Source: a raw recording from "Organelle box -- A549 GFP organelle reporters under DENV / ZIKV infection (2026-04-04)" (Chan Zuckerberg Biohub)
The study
Live A549 human lung adenocarcinoma cells, each well carrying one GFP-tagged organelle marker, were imaged in 3D every 6 h on a spinning-disk confocal, uninfected or infected with Dengue or Zika virus. The collection allows organelles and cell shape to be compared across conditions; for this marker there is one well per condition.

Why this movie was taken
It is one of 9 uninfected control fields (well A1) for this marker, and was not chosen for what it shows. Two grey panels show the same field. Left: GFP-tagged LAMP1, a lysosome marker, as the archive's maximum projection, which may not span the cells' whole depth; it is reduced in size and shown at gamma 0.7 with fixed contrast, and the brightest parts can saturate. Right: label-free phase reconstructed from brightfield, one plane. Scale 0.352 µm per pixel. There are only 5 frames, at 0, 6, 12, 18 and 24 h after the first, so cells can move, divide or detach unseen between frames. No virus was added here and no channel reports infection. Bleaching, drift and focus were not corrected. Fields of one well may overlap and are not independent replicates.

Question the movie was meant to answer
Without virus, do the amount, brightness and distribution of the LAMP1 signal, and the number, shape and spread of the cells, change over 24 h, and if so how?

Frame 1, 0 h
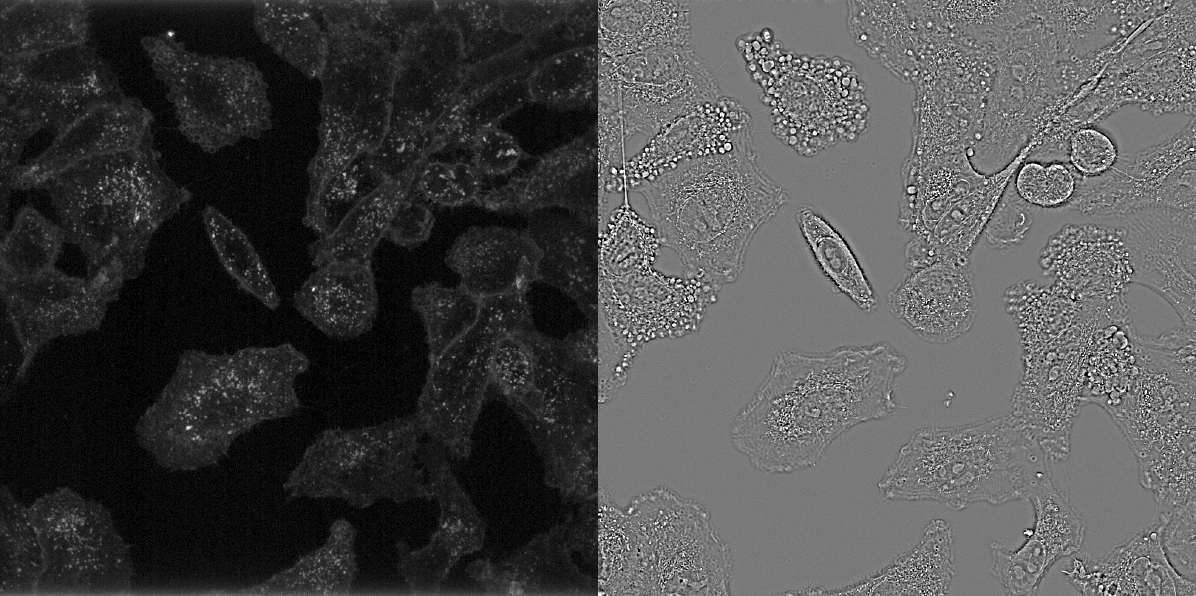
These A549 cells, an adherent lung adenocarcinoma line, carry GFP-tagged LAMP1, a heavily glycosylated protein of the membrane around lysosomes and late endosomes. In other work, new LAMP1 reaches lysosomes from the Golgi, partly via the cell surface, while motors carry lysosomes along microtubules toward the nucleus or the periphery, according to nutrients and stress. The movie asks how much this system and the cells' growth and shape change over 24 h without virus, the baseline for judging infection.

At the start, the cells form a patchy, subconfluent layer with open substrate to spread into. Most hold many separate LAMP1 puncta, often denser around the nucleus but reaching the periphery, as expected of a dispersed lysosome pool. Weaker signal along cell edges and contacts suggests some LAMP1 in the plasma membrane, though overlapping thin margins could contribute.

The population is already uneven. Two neighbouring cells are rounded, one of them two-lobed, probably in or just after division, although detachment is possible. Several others are studded with round, refractile bodies, perhaps blebs or vacuoles. They lack obvious matching LAMP1 rings, so swollen lysosomes seem less likely. Whatever stress this reflects, it did not come from added virus.

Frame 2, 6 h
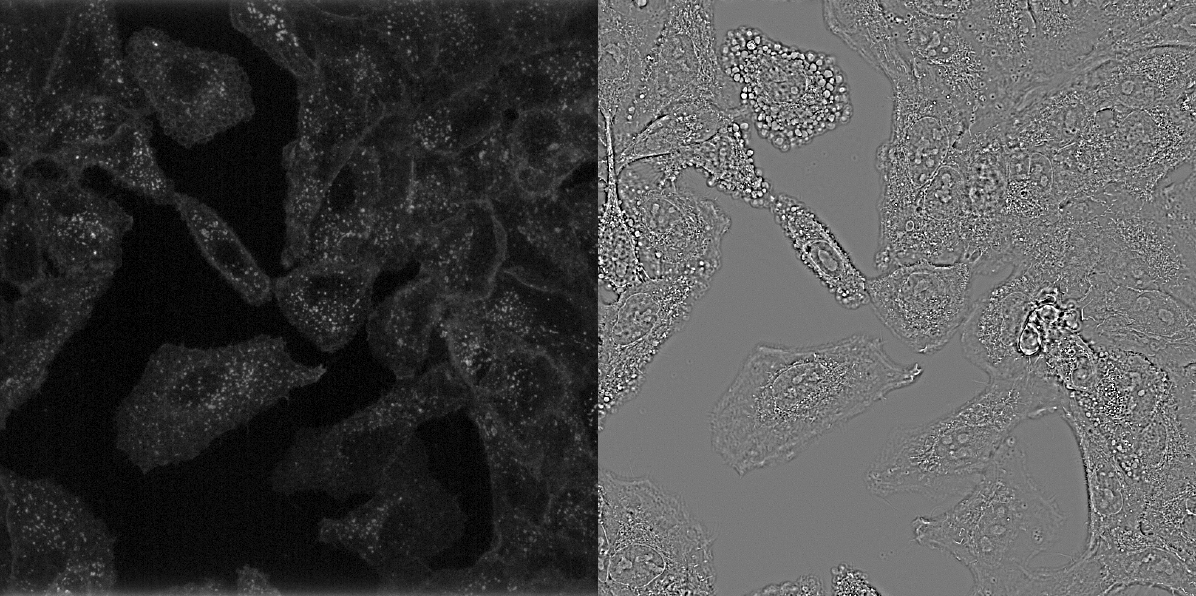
The cells are spreading and making new contacts, so the layer is becoming flatter and more continuous. The two rounded cells are gone and flat cells occupy their place, which fits division followed by respreading, although detachment between frames cannot be excluded. The isolated spindle-shaped cell has widened and now meets neighbours at both ends, while the large cell below it has extended a narrow process, probably through actin-driven protrusion and new adhesions.

LAMP1 puncta remain numerous and separate. In the large cell they are dimmer and more scattered, with fewer bright clusters, perhaps because lysosomes moved outward or the cell thinned; focus or bleaching could contribute.

The surface bodies are partly reversible: several cells on the right have largely lost them, yet one upper cell remains heavily studded and attached, and the spindle cell has gained some. Faint scalloped LAMP1 at the studded rim favours blebs bounded by plasma membrane. A refractile clump on the right may be a dying cell or its remains.

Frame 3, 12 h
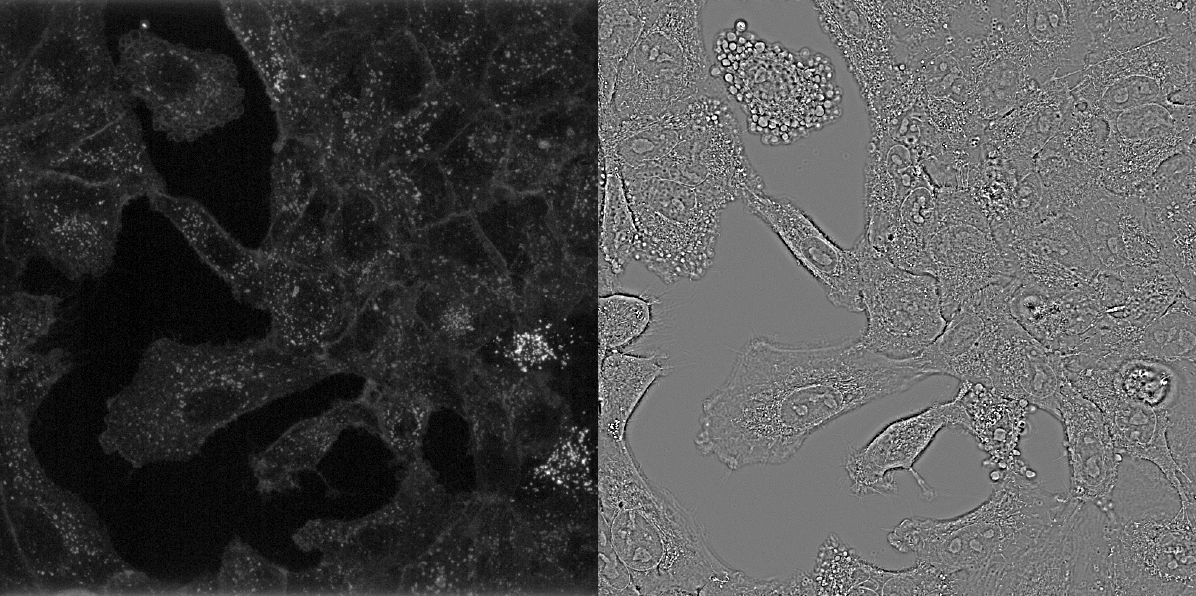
The layer fills in unevenly: coverage still rises, from about 71 to 78% of the field, while cells at its edges rearrange. The large cell has stretched a broad arm into the main sheet and the right-hand cells are packed closer, yet some cells at the left edge have drawn back and opened substrate. One of them is now compact and rounded with fine retraction fibres, which could be entry into mitosis or a simple loss of adhesion. Below, a narrowed cell trails a thin tail beside a neighbour that has begun blebbing. The spindle cell has lost its surface bodies while the upper cell stays heavily studded and attached, so this state can reverse in one cell and last 12 h in another.

Most cells keep dispersed LAMP1 puncta, but two dense clusters on the right are far brighter than anything there at 6 h, with little surface haze around them. Those cells may have expanded or loaded their lysosomes, or moved in already bright; autofluorescent granules are possible too. One cluster borders a round, refractile body, perhaps a dying or engulfed cell. The earlier clump has mostly gone, leaving a smaller round body, so clearance or detachment is plausible.

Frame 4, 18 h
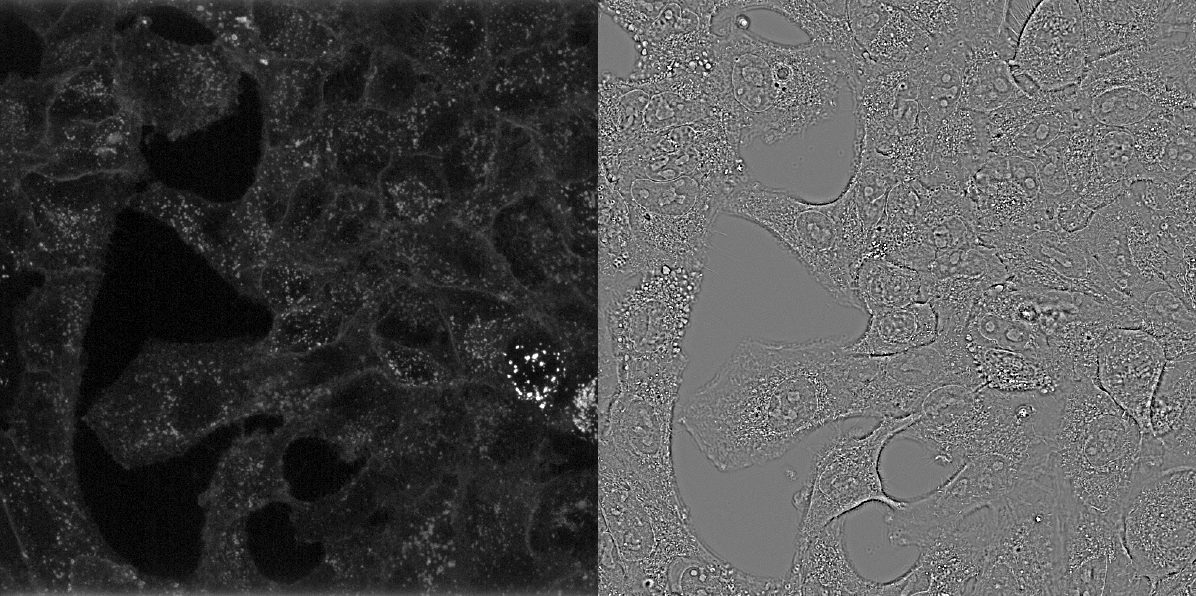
The cells are closing the layer again, and at least one is probably dividing. The left-edge cells that had drawn back have re-spread into a continuous margin, which the tip of the large cell now nearly touches, and the spindle cell has broadened into a triangle. The upper cell, studded since the start, has flattened, joined its neighbours and lost nearly all its surface bodies, so even its prolonged state was not terminal. Another left-edge cell is now studded, so the state keeps recurring. Below, the narrowed cell has anchored new processes, and concave margins suggest actomyosin tension between adhesions. Where one broad cell met the gap, two compact cells lie side by side, probably daughters, since short bright rods like the one in that cell persist in one of them.

LAMP1 stays dispersed in most cells. One very bright cluster now forms a ring of fewer, coarser puncta in a rounded cell that has no nuclear outline but short bar-like bodies at its centre. This fits mitosis, with lysosomes excluded from the spindle and chromosomes; in U2OS cells, mitotic lysosomes are also larger (PMC8909281). Saturation exaggerates spot size, and without a DNA label the stage is unproven. A second rounded cell at the upper border, with retraction fibres and no clear nucleus, also has a centre poor in puncta, though its lysosomes are dim. The refractile body beside the bright cluster is gone. The other bright cluster, if it is the same one, is more compact at the field edge.

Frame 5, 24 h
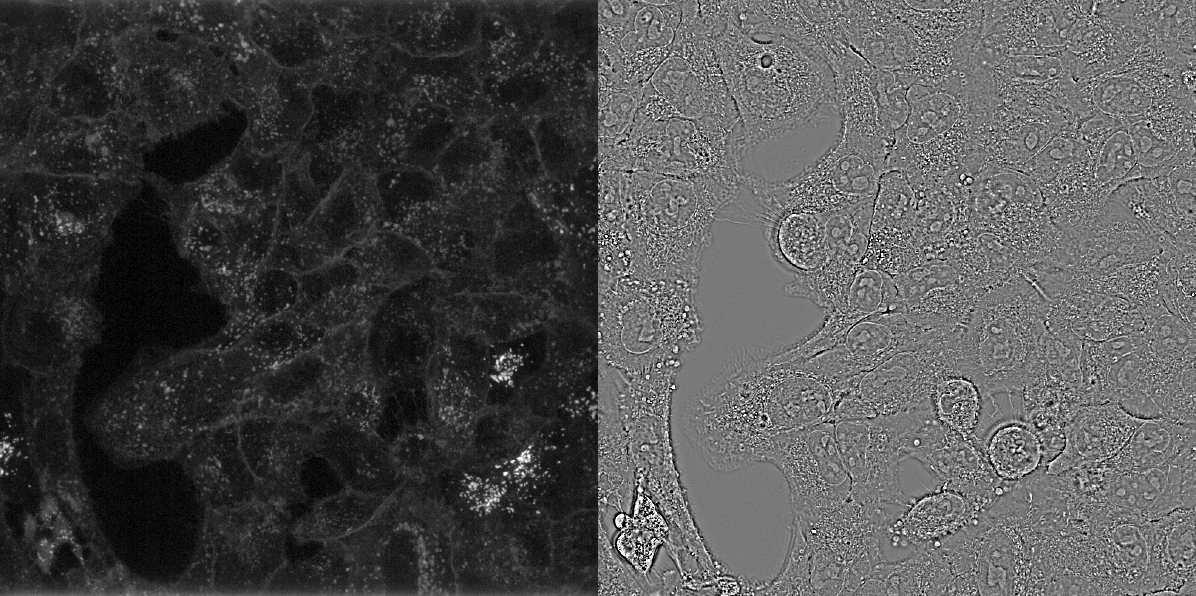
The cells continue to close the layer, now covering about 91% of the field against 86% at 18 h. The upper gap has shrunk, the central one has narrowed, and the tensed lower cell has merged with its neighbours as the openings beside it nearly fill. Closure is not uniform: the large cell has pulled its tip back from the left-edge cells, rejoining the two halves of the gap. A cell has rounded up at the central margin. Another in the lower right is round with an irregular central figure, possibly condensed chromosomes, so mitosis is likely there but unproven without a DNA label. The studded left-edge cell has spread and lost many of its surface bodies, though some persist along its free edge. A cell below has shrunk into a crumpled, blebbing, refractile body, probably dying, beside a neighbour drawn into a thin strand; its LAMP1 signal is a bright haze, from thickening or loss of intact lysosomes.

Most LAMP1 puncta remain dispersed, and brightness per cell area is at most slightly higher than at the start. The coarse ring is gone. Bright clusters of finer puncta now lie in several places, two of them side by side; if the ring's cell is among them, its lysosomes have regrouped, as expected after mitosis, and lasting swelling is less likely. Over 24 h, this uninfected field became more continuous while its lysosomes stayed variable, so rounding, surface bodies or a few bright clusters alone would not indicate infection.

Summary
Lysosomes are digestive compartments whose membranes carry LAMP1; in other work, motors on microtubules set their position while some LAMP1 cycles through the cell surface (PMC9452499, PMC13193097). In these uninfected A549 cells, numerous dispersed puncta persisted from 0 to 24 h, with weaker signal at cell margins and contacts, while the cells around those lysosomes reorganised. At 0 h they formed a patchy layer with two rounded cells and several studded with refractile bodies. By 6 h flat cells occupied the rounded cells' place, consistent with completed division. Cells kept making contacts, although some left-edge cells drew back at 12 h before a continuous margin re-formed by 18 h. The upper studded cell flattened between 12 and 18 h. Very bright LAMP1 clusters appeared at 12 h; at 18 h one lay as a coarse ring in a rounded, probably mitotic cell, and at 24 h finer clusters were present in several places. By then the layer was nearly continuous, with newly rounded cells and one probably dying near its left edge.

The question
Partly. Cells clearly covered more substrate and became more closely packed: coverage rose at every step, from about 63% at 0 h through 71, 78 and 86% to 91% at 24 h, allowing for about 14 µm of stage drift. Cell number rose, from roughly 30 visible nuclei or rounded cells to roughly 50 counted by eye, but without tracking, division cannot be separated from movement into the field. Shapes changed reversibly through elongation, rounding, blebbing and spreading. LAMP1 remained mostly punctate and dispersed. Its summed signal rose by about 60%, mainly because more area held cells; brightness per cell area rose only about 10%. Three other uninfected fields from this well, which may overlap, instead dimmed by about 6 to 22%, so no consistent brightening is shown. A minority of very bright clusters at 12, 18 and 24 h were the exception, contributing only a few per cent of the signal. Projection, saturation, bleaching and focus limit these comparisons.

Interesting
First, the upper cell stayed attached and studded from 0 to 12 h, then spread by 18 h. This could be prolonged but survivable blebbing through weakened membrane–cortex attachment. Recovery is clear; the mechanism is uncertain. Minute-scale imaging with membrane, actin and caspase reporters would test it.

Second, the very bright clusters lie in areas with little surface haze. These cells may retain LAMP1 in lysosomes, or may express little GFP-LAMP1 and hold autofluorescent granules. Similar clusters occur in one Dengue and one Zika field but not in three other uninfected fields, so they are neither universal nor specific to infection. The ring was probably one such population arranged around a mitotic spindle; its enlarged spots fit larger mitotic lysosomes in other cells (PMC8909281), but cluster identity between frames is not established. Spectral imaging of unlabelled cells, LAMP1 antibody staining, a DNA label and faster imaging would separate these.

Third, the recovered upper cell holds a large round body at 18 and 24 h, without an obvious bright LAMP1 ring. It could be a macropinosome, retrieved membrane or engulfed debris, or could lie on top of the cell; confidence is low. Dextran uptake, labelled debris and phase z-stacks would help decide.

